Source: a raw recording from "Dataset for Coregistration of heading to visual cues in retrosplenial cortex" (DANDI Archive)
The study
The authors ask how mouse retrosplenial cortex aligns the sense of heading with visual landmarks. Awake head-fixed mice walk in an air-floated circular chamber with visual cues on its wall. A motor turns the chamber, so heading relative to the cues changes while the head stays still.

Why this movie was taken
It is one of many recordings made under different cue and lighting conditions, and was not chosen for its content. The session is labelled 'light fade'; some sessions switched between light and darkness, but whether lights were on in this clip is not recorded. Male mouse SKKS100 (Slc17a7-Cre, TITL-GCaMP6s) expresses GCaMP6s in excitatory neurons; cell bodies and neuropil brighten when neurons fire. Single two-photon fluorescence panel, 920 nm excitation, 1.82 µm per pixel (field about 690 µm). The 53.7 s excerpt has 180 frames, 0.3 s apart, each averaging three raw frames, with 2x2 binning, light smoothing and fixed contrast. No motion or bleaching correction; orientation may be rotated or mirrored. Chamber still 0-3.8 s at heading about -41°, then turning at about 20°/s from 3.9 s to the end; full turns completed at 22.0 and 40.0 s.

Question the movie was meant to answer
Does the activity of individual neurons or neuropil vary with chamber movement or heading, and is any pattern repeated across turns?

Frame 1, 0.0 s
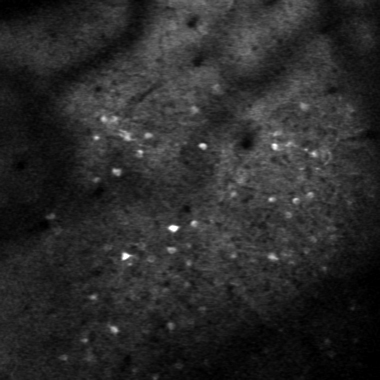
This is a patch of excitatory neurons in the retrosplenial cortex of an awake mouse, whose heading relative to the wall cues is set by the chamber. Retrosplenial cortex receives visual input and head-direction signals, the latter largely by way of the anterior thalamus, and in other work some of its neurons fire preferentially at particular headings or landmarks. When a neuron fires, calcium enters through voltage-gated channels and binds GCaMP6s, whose fluorescence then takes a second or more to fade, so each soma reports recent spiking. The neuropil pools dendrites and local excitatory axons; afferents from outside cortex probably carry little sensor.

The chamber is still at about -41°, and the population looks sparse: a few dozen somata stand out from the neuropil, and two or three below the centre are very bright. Most other cells are faint, some visible only as dim rings, as expected when the sensor stays out of the nucleus. Blood vessels leave dark bands and spots because they lack sensor and absorb light, so the dim neuropil beneath them need not be quiet.

A single frame cannot separate firing from high resting calcium or strong expression; filled-looking, persistently bright cells could be overexpressing. Rotation will test this: heading-tuned cells should brighten at the same heading each turn, about every 18 s, whereas movement-driven cells should change at onset.

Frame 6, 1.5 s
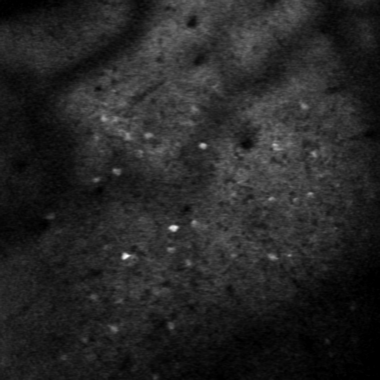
Many of the neurons that were bright at the start are losing calcium signal while the chamber is still, so neither rotation nor a change of heading can explain it. The soma beside the large dark vessel, several in the group below it and several in the upper-left cluster dim steadily over 1.5 s, some by half, and the fine processes near both clusters fade too. This gradual, shared decline is what GCaMP6s would show if these cells had fired together just before the clip and calcium was now being pumped out and buffered. The trigger, perhaps a movement or arousal change, is unseen.

The neuropil dims by only about a tenth, which argues against a simple loss of light. A slight shift in focal depth could still contribute, because some fine dark spots and cell outlines also change.

The two brightest cells remain the brightest but also dim, by about a fifth, so at least part of their signal is probably recent firing rather than fixed expression; display saturation could hide more. This falling baseline must be considered when judging responses at rotation onset.

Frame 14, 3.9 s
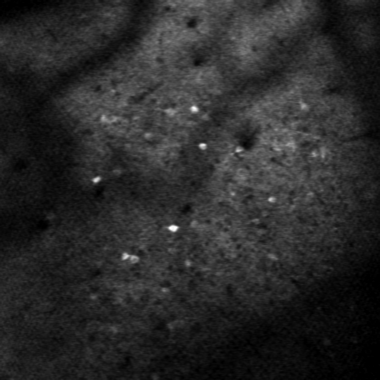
Individual neurons are now firing at separate times while the chamber is still, so this patch has ongoing activity that needs neither rotation nor a heading change. The soma beside the dark vessel band in the upper centre brightens from about 2.4 s and stays bright. One on the left is already brighter by 1.8 s, and one right of centre peaks near 2.7-3.0 s and then fades, as a short burst would look through GCaMP6s. Their staggered timing, with neuropil and vessels nearly steady, argues against one focal shift. Locomotion, arousal or local recurrent input could be driving them.

Most cells that were fading keep fading. One of the two brightest cells has also dimmed while its ring-like neighbour brightened, and the other dipped until 2.1 s and then recovered, so neither is simply fixed overexpression.

A soma beside the round vessel lights up at 3.3 s, and a soma with a thin process in the upper centre begins to rise at the same time. Both precede the first turn of the chamber by about half a second, so rotation cannot have started them; the mouse may have begun to move, or they may be spontaneous.

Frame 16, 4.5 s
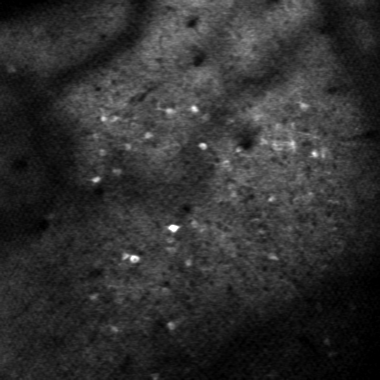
Within about 0.6 s of rotation onset, many neurons gain calcium signal together, as expected if the turn or the mouse's reaction to it recruits the population. Somata in the upper-left cluster, one at the right and another low in the field brighten mainly between 4.2 and 4.5 s; the upper-centre soma with a visible process keeps rising, but it had started before the chamber moved. Fine processes beyond the round vessel and the neuropil brighten too, consistent with dendrites and axons becoming active. Heading has changed by only about 12°, so visual motion (if the lights are on), walking, the floor moving under the feet or arousal is a likelier shared drive than many cells' heading tuning. Vestibular input, which dominates turning-speed signals in mouse retrosplenial cortex in other work [PMC8823706], should be absent because the head does not turn.

The response is mixed: the ring-shaped neuron brightens steadily while its neighbour dims, and the soma right of centre keeps fading. The soma beside the round vessel also dims, so its earlier brightening was brief.

The background brightens by a similar 15-20% almost everywhere, even in shadowed tissue under vessels, and some vessel outlines change, so a focal shift as the chamber starts could add to the neural response. There has been only one onset, so later turns can test heading but not this response.

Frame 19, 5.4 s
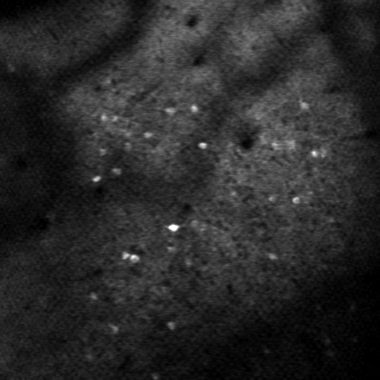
The shared surge at rotation onset is subsiding although the chamber keeps turning, so it looks more like a response to the start of movement than to ongoing rotation. The neuropil and bright processes beyond the round vessel dim steadily, as do several somata that had joined in, and the soma beside that vessel nearly disappears. Calcium is probably being cleared faster than new spikes add it.

One neuron right of centre does the opposite: almost indistinct at 4.5 s, it emerges by 5.1 s and is a bright ring by 5.4 s, consistent with a burst of firing. It rises about a second after onset, after roughly 25-30° of rotation, so it could be tuned to this heading or simply fire late. Brightening again near 23 and 41 s would favour heading.

The earlier ring-shaped neuron now dims and loses its clear ring while its neighbour brightens slightly. With vessel outlines also changing, a focal shift probably contributes to that reversal and to some of the fading.

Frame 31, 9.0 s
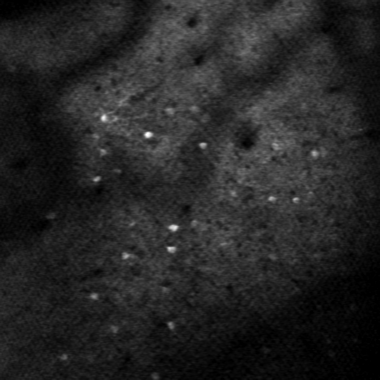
Activity is passing from one set of neurons to another as the chamber turns steadily from about 30° to 100° past its start, which a lasting, uniform response to movement would not produce. The neuron right of centre peaks near 6.0-6.6 s and then fades, and the ring-shaped neuron of the pair fades too. Meanwhile an upper-left soma brightens from about 6.3 s, the one below the brightest cell rises gradually from 6.0 s, and two more rise from about 7.2-7.8 s; all four are bright by 8.4 s. A small soma at the lower-left edge of the patch, almost dark since about 2 s, also switches on abruptly at 8.4 s, at about 90° past the start.

The upper-left soma's rise is accompanied by branching processes, clearest at 7.8-8.4 s. These are probably its dendrites, filled with calcium by backpropagating spikes or synaptic input.

The large vessels change little, so a focal shift explains this staggered turnover poorly. Heading or cue tuning could, but so could spontaneous firing; repeats near 26 and 44 s would favour tuning. The brightest neuron also dims by 9.0 s, so part of its signal was activity rather than fixed overexpression.

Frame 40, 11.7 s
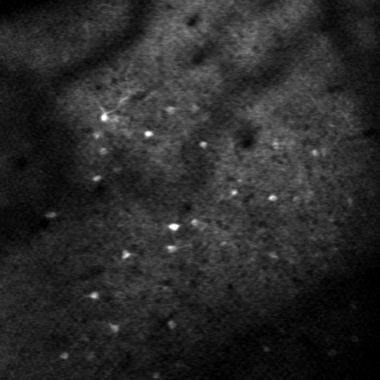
Different neurons continue to rise and fall as the chamber turns from about 100° to 155° past its start, though part of the late change is probably a focal shift. The soma below and left of the round vessel brightens at about 9.9 s, holds, then is clearly brighter by 11.4 s. To its right, one of two similar neighbours brightens as the other nearly disappears, so they do not simply share one movement signal. The brightest neuron recovers from its dip by 9.9 s, while the one below it fades late. The small soma at the lower-left edge stays on throughout.

The upper-left soma has stayed bright since about 8.4 s. That spans over 60° of heading, so any tuning would be broad; sustained firing fits too. By 11.4-11.7 s its thin branches give way to thicker dendrites, while small vessel outlines blur and the image jumps by about a micrometre, suggesting a slightly different depth. The brightening of several lower somata is therefore ambiguous. Repeats near 29 and 47 s would favour heading.

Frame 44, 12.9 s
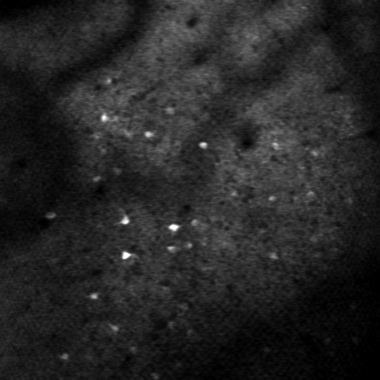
A previously indistinct neuron fires strongly as the chamber reaches about 170° past its start. The soma just above the triangular one, left of the brightest cell, is invisible at 12.0 s, a dim ring at 12.3 s and bright by 12.6 s, with a short process that is probably a dendrite. So quick a rise suggests a burst of spikes, and the steady brightest cell nearby argues against focus alone. The triangular soma below brightens too, mostly by 12.3 s, so the two may share input, as may the soma just left of the round vessel.

Meanwhile the soma below and left of that vessel and its right-hand neighbour fade steadily, ending short bouts. The upper-left soma stays bright but dims slightly as its dendrites disappear. Thin processes clear calcium quickly, but blurring small vessels mean depth still drifts. Recurrence of the new burst near 30 and 48 s would favour heading tuning.

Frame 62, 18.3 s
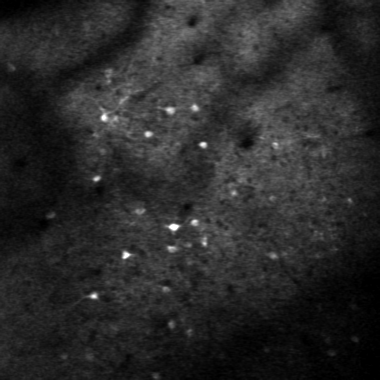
The neuron above the triangular one ends its bout while others take over, as the chamber turns from about 180° to 290° past its start. After 14.7 s it fades over about 3 s until it is almost lost, as calcium would once strong firing stops. The triangular soma stays bright, which weakens the idea of shared input. A ring-shaped neighbour just right of the fading cell emerges slowly from about 14 s.

In the upper centre, the soma beside the vessel band, which had faded after its bout around rotation onset, is bright again by 13.8-14.1 s, fades until 17.4 s, then brightens once more. Its earlier bout came near the starting heading, so it is not tied to one narrow direction. Beside it, the soma with a thin process rises gradually throughout, so the pair follows different time courses. Repeats near 32 s for the first and 35 s for the second would favour heading.

The upper-left soma has now stayed bright through almost 200° of rotation, making narrow heading tuning unlikely. Its dendrites reappear at 16.5 and 18.3 s but weaken between. Because several cells also brighten together after 17.4 s, a brief focal shift could mimic shared firing.

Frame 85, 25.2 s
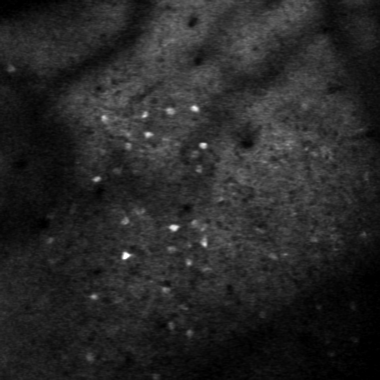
As the chamber finishes its first turn at 22.0 s and begins repeating headings, the active set keeps changing, and the early repeats do not favour a fixed heading for each neuron. The neuron above the triangular one is absent at 21.6 s but bright by 22.5 s, with a short process, then fades by 25.2 s. It appears to be the cell that fired at 12.6 s, so its two bouts fall roughly 160° apart, which argues against a single narrow heading preference. The triangular soma brightens with it again, reviving the idea of shared input.

Right of centre, no bright ring returns by 25.2 s, although the earlier burst there peaked at the matching headings. The upper-left soma ends its long bout after 21.6 s as its dendrites fade. A neuron far right of the upper-centre pair, lit in the first seconds of the clip, switches on sharply at 18.9 s and declines over the next few seconds, while the right-hand member of that pair stays bright from about 20.4 s.

These staggered changes fit spontaneous or behaviour-linked firing, though broader tuning remains possible. A brief general dimming at 19.5 s is probably partly focal.

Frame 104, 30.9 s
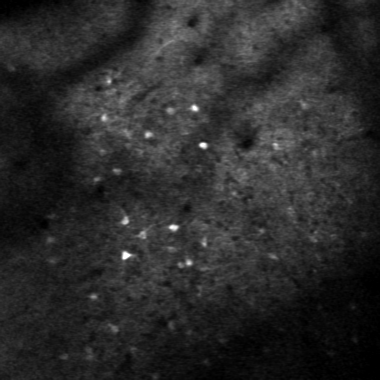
Two neurons now give the best signs yet of activity repeating with heading. The small soma at the lower-left edge switches on abruptly at 27.3 s, peaks near 28.5 s and is fading by 30.3 s. Its first-turn bout ran from 8.4 to about 13.5 s, so both bouts cover about 105-160° past the start, although the first began a little earlier. A brief image shift at 27 s is too short to explain a bout of about 3 s.

The cell above the triangular one, faint at 28.2 s, brightens modestly by 28.8 s, dips, then is bright at 30.9 s with a dendrite-like process, matching its first-turn burst 18 s earlier at about 180° past the start. Its extra bout near 22.8 s still argues against tuning to that heading alone, and one repeat of either cell could be chance. The triangular cell also dims near 28.2 s and recovers by 29.1 s. Their third joint rise strengthens the case for shared input, although their time courses are not identical.

By 30.9 s a soma with a slanted dendrite appears between this pair and the brightest cell, while a lower soma and its neighbour brighten, as does one far upper left. This looks like a brief shared recruitment, perhaps by arousal or walking, but a small depth shift could contribute. Other cells keep separate schedules: an upper-left soma and one right of the round vessel both peak around 28.2-29.1 s.

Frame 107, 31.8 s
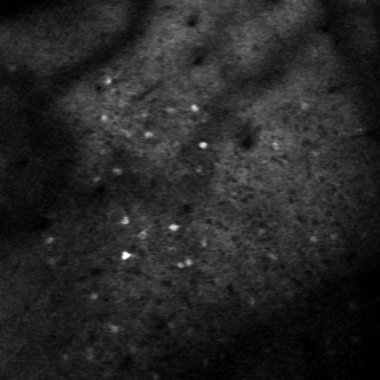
The brief shared recruitment is subsiding as the chamber turns from about 180° to 195° past its start, much as the surge at rotation onset did. The neuron with the slanted dendrite fades, its dendrite clearest at 31.2 s and faint by 31.8 s. The cell above the triangular one dims slightly and loses most of its process, while the triangular soma stays bright. Thin dendrites probably clear calcium faster than somata, so these cells may already be firing less.

A few neurons do the opposite: a dim ring appears below the bright soma left of the round vessel at 31.2 s and persists, and somata at the far left and lower right brighten. In the close pair below the brightest cell, one member fades as the other gains slightly.

The neuropil and several steady somata also dim, and a slanted vessel sharpens, so a small depth shift probably exaggerates the decline. Under one second cannot test heading tuning.

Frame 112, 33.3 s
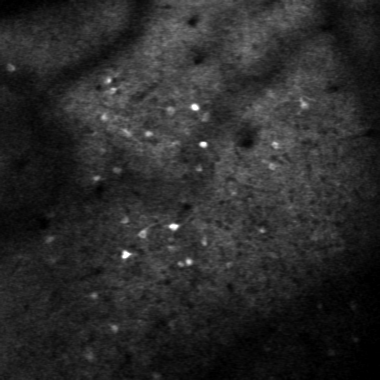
The active set turns over again as the chamber goes from about 195° to 225° past its start. The neuron with the slanted dendrite regains signal, its dendrite extending clearly toward the brightest cell by 32.7 s, so it is probably still firing in bouts. The cell above the triangular one keeps fading, somewhat sooner than at matching headings on the first turn, while the triangular soma stays bright, which again shows that their drive is only partly shared.

The right-hand soma of the upper-centre pair recovers from a brief dip at 31.8 s, is bright by 32.4 s and holds. The same cell brightened at matching headings from 13.8 s, but this time it had already been bright for most of the last 11 s, so the match supports heading tuning only weakly. Far to its right, a neuron fills with thin processes from 32.1 s, probably dendrites carrying calcium during spiking or synaptic input; it was dim at matching headings one turn earlier. An elongated upper-left soma and several smaller ones also emerge by 32.4-33.3 s; small vessel outlines still waver, so slight depth changes could reveal some of them.

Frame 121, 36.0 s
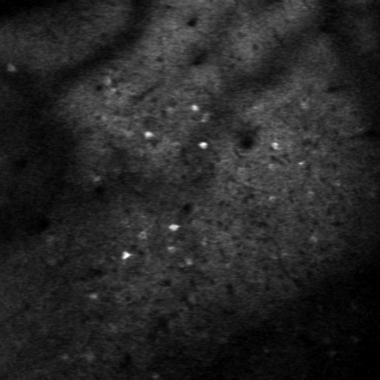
The group of neurons recruited over the last few seconds falls quiet one by one as the chamber turns from about 225° to 280° past its start. The far-right neuron loses its processes by 34.2 s. The soma with the slanted dendrite fades over about a second to a dim ring, and several upper-left and lower somata decline steadily, as calcium would once spiking slows.

Other neurons gain signal: the soma left of the upper-centre cells is brighter by 34.2 s and stays so, the one right of the round vessel brightens over the same second but sags again by 36.0 s, and one below the brightest cell emerges weakly by about 35 s. The triangular soma remains bright.

The bright upper-centre soma dims by 36.0 s, broadly matching its first-turn fade. Its left-hand neighbour does not repeat its gradual first-turn rise, so heading gains only weak support.

Small somata also appear right of the round vessel as fine vessel outlines change, so a slight depth shift probably adds to both losses and gains.

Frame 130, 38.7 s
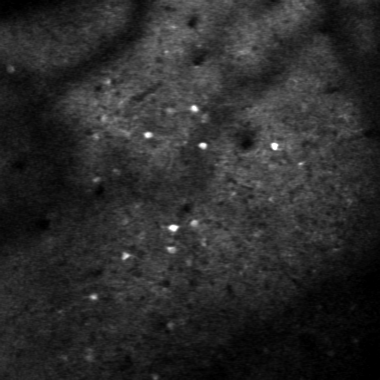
Several neurons build up calcium while the triangular neuron winds down, as the chamber turns from about 280° to 335° past its start. The soma right of the round vessel rises in steps from 36.9 s and is among the brightest by 38.4 s, and the one below the brightest cell strengthens over the same period, so both probably keep adding spikes faster than calcium is cleared. The soma just right of the brightest cell, almost indistinct before, emerges by 38.4 s and is clear by 38.7 s, probably a new burst. The triangular soma loses signal from about 37 s.

The bright upper-centre soma recovers from its dip by 36.9 s and holds. Its bright-dim-bright sequence roughly repeats the one 18 s earlier, but it was also bright through most of the first half of this turn, when it had mostly faded on the first. That pattern fits frequent bouts at least as well as heading or cue influence.

Several small right-hand somata fade by 38.4-38.7 s as fine vessel outlines shift, so those losses could be focal.

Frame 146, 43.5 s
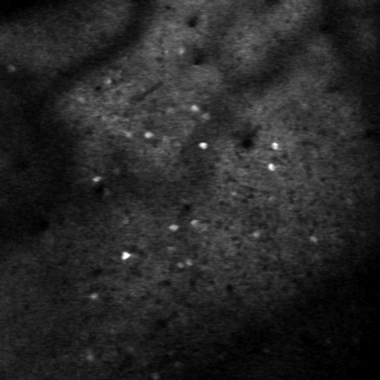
The neuron above the triangular cell fires again as the second turn ends at 40.0 s. Dim at 38.7-39.0 s, it is bright with a dendrite-like process by 39.3 s, fades from about 41 s and is mostly gone by 43.5 s. This overlaps in heading with its bout one turn earlier, around 22.8 s, though its peak comes about 30° sooner, and its other bouts matched near 180°. It may therefore prefer two roughly opposite headings, as some rat retrosplenial neurons do in two-compartment rooms with mirrored cues [PMC6055052], although a spontaneous cycle of about 9 s or arousal could produce the same timing. The triangular cell brightens alongside it again, but stays bright longer.

Below the soma right of the round vessel, a neuron that was only faint before jumps in signal at 39.0-39.3 s and peaks near 41-42 s. It lies some 70 µm from the cell that burst around 6 s, so it is not a repeat of that burst; the earlier cell shows only a weak flicker near 39.3-41.7 s.

The brightest cell fades by 43.5 s as the soma below it nearly disappears, while a close pair lower down emerges from 41.1 s.

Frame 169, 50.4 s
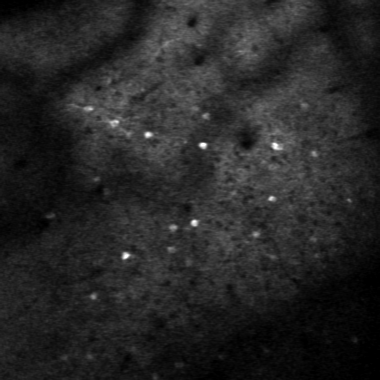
The candidates for heading tuning return once more, but weakly. The small soma at the lower-left edge rises from about 45.9 s, peaks at 46.8-47.4 s and fades by about 48.5 s, at 140-150° past the start. That is its third bout at similar headings on successive turns, about two-thirds as strong as before. The neuron above the triangular cell brightens only faintly at 49.2-49.8 s, near 190°, reaching about a fifth of its earlier peak, and is nearly gone by 50.4 s. The triangular soma jumps at 48.9 s, so the pair rises nearly together again. Slow depth drift could weaken both repeats, but variable input or behavioural state could too.

Elsewhere, activity passes between neighbours. The brightest cell recovers by 44.7 s, then fades after 46.8 s. The soma just right of it starts about a second later and stays bright, probably through continued firing. Right of centre, one neuron loses calcium steadily from 43.5 s while another below it emerges at 46.8 s and is bright by 48.0 s.

In the upper-left cluster, a soma and its processes brighten briefly at 45.9 s and again from 49.2 s. By 50.4 s a second soma has a bright process, probably a dendrite carrying calcium during spiking or synaptic input.

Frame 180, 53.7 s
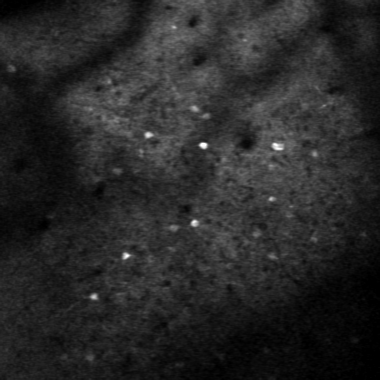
The upper-left neurons finish a short joint bout as the chamber turns from about 210° to 275° past its start. Two somata and the processes running between them peak near 51.0 s and are nearly lost by 53.1 s. Their steady decline fits calcium clearance after a burst, while the soma left of the round vessel stays bright. These two were silent at matching headings one turn earlier, so this bout is not a heading repeat. A third soma above them, which was bright near 31-33 s, does brighten again at 51.3 s, at roughly similar headings.

Others follow separate schedules. A small soma below this cluster lights up at 51.3 s, at headings where it also lit near 34 s, but it has fired at several others. The right-hand soma of the upper-centre pair, bright at about these headings on the second turn, is dim until it rises at 53.1 s. The triangular neuron remains bright, and its upper neighbour does not fire late.

Over about 2.75 turns, activity is varied and mostly staggered. A few neurons repeat with heading, best the small soma at the lower-left edge, but most do not. Behavioural state or spontaneous firing probably contributes, and slow depth drift limits the test.

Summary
Excitatory neurons in this patch of retrosplenial cortex fire in bouts. Each bout lets in calcium, which GCaMP6s reports as a rise in fluorescence that fades over a second or more once firing slows. Visual, head-direction and behaviour-related inputs probably reach these cells, but the clip cannot separate them; turning signals from the inner ear should be absent because the head stays still.

With the chamber still (0-3.8 s), many neurons lost signal together while a few began bouts of their own, some within the last half second. Somata, processes and neuropil brightened soon after rotation began (4.2-4.5 s) and subsided by 5.4 s despite continued turning, which suggests a response to onset or a reaction of the mouse. Activity then passed among neurons in mostly staggered bouts, with smaller shared recruitments near 17.4-18.3, 30.9 and 39.3 s. Some bouts, as in the neuron above the triangular one, lasted a few seconds; others spanned most of a turn. By 53.7 s the brightest early neuron was dim and its right-hand neighbour bright, but the two had not alternated before about 45 s. Small depth shifts probably altered some apparent gains and losses.

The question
Partly. The onset rise (neuropil up 15-20% at 4.5 s) was the largest shared event in the clip. Two other recordings of this mouse also brightened at onset, whereas in three recordings of two other mice no rise stood out from ongoing fluctuation. There was only one onset here, the background rose almost everywhere, vessel outlines changed and some cells had started earlier, so a movement effect is plausible but not separable from the mouse's own behaviour or a focal shift.

A few neurons repeated with heading. A small soma at the lower-left edge fired on all three turns, peaking near 12.0, 28.5 and 47.1 s, about 130-160° past the start; among 79 cells its match between turns was slightly better than the best expected by chance. The neuron above the triangular one fired near 12.6 and 30.9 s and faintly at 49.5 s (about 180°), and also near 22.8 and 39.3 s (close to the start heading). The upper-centre soma's repeat (13.8-18.3 and 32.4-36.9 s) is weaker, because it was bright for much of the second turn and dim on the third. The neuron right of centre that burst at 6 s never returned at that strength. Across all cells, activity on different turns was only weakly similar, so widespread heading tuning is not shown, though fewer than three turns cannot exclude broad or variable tuning.

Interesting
1. The lower-left edge soma could be tuned to one heading or cue, with a response that weakened by the third turn. Its three bouts are clear and outlast the brief image shifts; the cause is uncertain, since it was picked from many cells. Reversing the rotation, or turning off the lights, would show whether the bouts follow heading, cues or elapsed time.

2. The neuron above the triangular one and the triangular cell rose nearly together five times (about 12.3, 22.2, 28.8, 39.3 and 48.9 s), more alike than chance alignment predicts, so they probably share input. Two-heading tuning or a slow arousal rhythm could set the timing. In rats, some retrosplenial cells fire in two opposite directions in rooms with mirrored cues [PMC6055052]; this mouse was also recorded with identical cues on opposite walls, in unknown order. Changing rotation speed while tracking pupil and locomotion would separate heading from elapsed time and arousal.

3. The soma left of the round vessel never goes dark, yet its signal varies about twofold, lowest near 9, 25.5 and 45 s. It probably combines high resting fluorescence with near-continuous firing, and display saturation hides its peaks. Cell-attached recording and a check for sensor in the nucleus would separate these.

